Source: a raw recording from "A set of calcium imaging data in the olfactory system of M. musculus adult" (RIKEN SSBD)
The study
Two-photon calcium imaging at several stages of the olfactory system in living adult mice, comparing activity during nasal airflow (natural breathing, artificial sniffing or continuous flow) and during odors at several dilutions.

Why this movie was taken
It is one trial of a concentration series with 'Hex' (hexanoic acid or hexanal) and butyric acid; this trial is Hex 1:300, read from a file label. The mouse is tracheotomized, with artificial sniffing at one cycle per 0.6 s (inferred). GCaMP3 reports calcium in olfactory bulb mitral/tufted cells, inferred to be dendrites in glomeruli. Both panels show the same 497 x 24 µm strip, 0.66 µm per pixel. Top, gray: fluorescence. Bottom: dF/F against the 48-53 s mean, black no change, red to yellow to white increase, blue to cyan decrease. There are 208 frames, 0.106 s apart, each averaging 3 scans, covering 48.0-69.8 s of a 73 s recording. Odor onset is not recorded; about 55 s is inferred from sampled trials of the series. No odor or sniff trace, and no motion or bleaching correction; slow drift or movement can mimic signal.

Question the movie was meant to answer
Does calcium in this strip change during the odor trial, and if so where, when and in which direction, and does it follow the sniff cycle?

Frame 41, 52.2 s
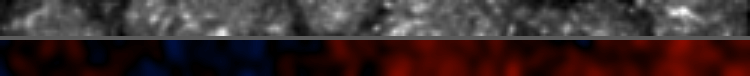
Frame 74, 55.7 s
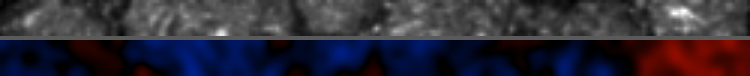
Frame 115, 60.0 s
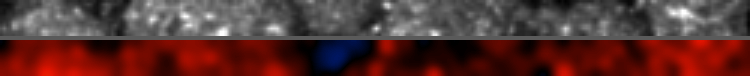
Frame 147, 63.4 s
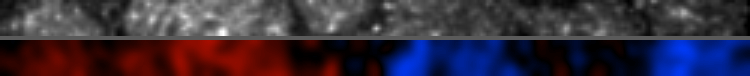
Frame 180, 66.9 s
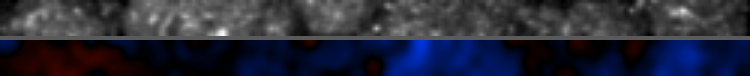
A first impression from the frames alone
During Hex some glomeruli move later in the sniff cycle while the far end keeps its phase. Before odor the order of tufts within the 0.6 s cycle is largely conserved. From about 56.5 s the broad glomerulus and the patch beside it run about 0.07-0.1 s later (measured in the notes), whereas the far end does not move. At 56.6-57.3 s the broad glomerulus and that patch are strongly positive while the far end is already weakening. This suggests odor replaces the airflow-driven phase with an odor-driven one in each glomerulus, rather than just adding amplitude to the sniff response. Movement or bleaching would not readily shift phase in one glomerulus and spare its neighbour. The shift is about one frame, and a change in waveform or GCaMP3 kinetics could imitate it.

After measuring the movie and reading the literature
Odor delays some glomeruli within each sniff
In both Hex trials examined, from one mouse, calcium in two neighbouring odor-processing units of the olfactory bulb peaks about a tenth of a second later in each artificial sniff while a third unit in the same strip moves by less than 20 thousandths of a second; this matches a result already published in what is very probably the source study.

What causes the shift is untested: no blank, continuous-flow trial or sniff trace was available. That the shift exists is well supported, in 2 of 2 Hex trials from one mouse.

Every glomerular patch pulses with the 0.6 s artificial sniff before odor. The first reader claimed that during Hex two patches pulse later while the far end keeps its phase. Relative to the far end, the broad glomerulus moves 96 ms and the adjoining patch 81 ms later at 1:300, and 105 and 98 ms at 1:8100, beyond every pre-odor window. Troughs and rising edges shift as well as peaks, subregions agree, and detrending or gray-scale handling does not matter.

Some measurements go against the reader's wording. All five other glomeruli are delayed against the far end, so it is the exception. It moves slightly itself, -7 and -18 ms. The shift does not fully reverse: 16-60 ms remains at the end of the trials. With butyric acid the far end loses its rhythm, so the comparison fails in 3 of 3 trials. In absolute phase, the central glomerulus then runs 27-61 ms early while the broad one lags 12-57 ms.

Could the movie's processing produce it? Frames average three scans and the gray panel is lightly smoothed, which treats all patches alike and cannot delay only some of them (inference). The nominal frame interval does give a false common drift, removed by using the far end as reference. Lateral motion is at most 0.02 px; axial motion was not measured. A ramp, gain change or saturating indicator moves phase by at most 3 ms. Slower indicator decay could add at most 73 ms, from an unlikely fast baseline: too little for these two patches, though not for the smaller shifts elsewhere.

The reader's mechanism, replacement of the airflow phase, goes too far. Subtracting the old rhythm leaves a similar-sized component 140-176 ms later, and in the adjoining patch the old component can be wholly intact. Late excitation, or inhibition of the early cycle, fits equally. Scaling of a fixed rhythm is excluded.

The record has no paper text. Its design matches Iwata, Kiyonari and Imai 2017, which I could not open. PMC12506969, the nearest paper I opened, summarises that study as showing that odors shift the phase of airflow-driven mitral/tufted oscillations, and that shifts vanish without mechanical input. What remains is the values for these glomeruli and an unresolved mechanism. The finding is sound but very probably the source study's own result, so I score it low.

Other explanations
1. Slow ramp, gain change or step on an unchanged rhythm: simulated, -3 to +3 ms. Rejected (<2%).

2. Indicator kinetics or saturation (about 5% as main cause). Saturating (Hill) indicator with a ramp: -2.8 to +0.2 ms. Slower single-exponential decay can add at most 73 ms even from an unlikely fast 0.1 s baseline, 43 ms from 0.2 s and 29 ms from 0.3 s, below G4's and G5's shifts relative to G6. The G1 and G3 shifts at 1:300 (54, 41 ms) are within what the fast-decay cases allow.

3. Motion, focus, clipping: sniff-locked motion at most 0.02 px, clipping at most 0.5%, subregions agree. Lateral cause <2%; axial movement not measured.

4. Change in pump timing: would move G6 as well; at most 7-18 ms in Hex. In butyric acid a common offset cannot be excluded.

5. Sniff-locked inhibition trimming the early part of the cycle rather than later excitation: open, about 35%. G4 lags in butyric acid while its mean is suppressed (-0.11 to -0.19).

6. Near-identical responses at 1:300 and 1:8100 from odor left in the line, rather than concentration-invariant timing: cannot tell.

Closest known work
Nearest that I opened: PMC12506969, reporting Iwata et al. 2017: odors shift the phase of airflow-driven mitral/tufted oscillations. Same phenomenon; left over here are only these glomeruli's values and the addition-versus-replacement question. Iwata et al. itself was not opened.

PMC7378796 (opened): sniff-locking in mouse bulb and odor-evoked phase shift in mitral cells, described as phase advance; here mostly delay, in glomerular calcium.

PMC6597857 (opened): artificial inhalation and two-photon imaging show diverse odor latencies across mitral/tufted cells; clean-air responses were rare, so no shift from an airflow phase.

PMC8059884 (opened): diverse inhalation-linked latencies of glutamate input to mitral/tufted cells; different reporter.

PMC3027679 (abstract only): nasal flow and bulbar odor response, rat.

PMC8691435 (abstract only): superposed mechanosensory and odor codes, honey bee.

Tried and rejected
- Exact 0.6 s with 0.106 s frames: gave a common false drift of 60-90 ms, removed with the measured frequency and G6 reference.
- Ramp, gain, step and saturation simulations: no meaningful shift. Slower decay: at most 73 ms.
- Gray-scale linearisation, detrending order, window: no material effect on G4 or G5.
- Motion and clipping: negligible.
- G6 as reference in butyric acid: unusable.
- First-cycle timing: smeared by 11-17-frame windows, not claimed.
- Open copy of the likely source paper: none found; search quota used up.

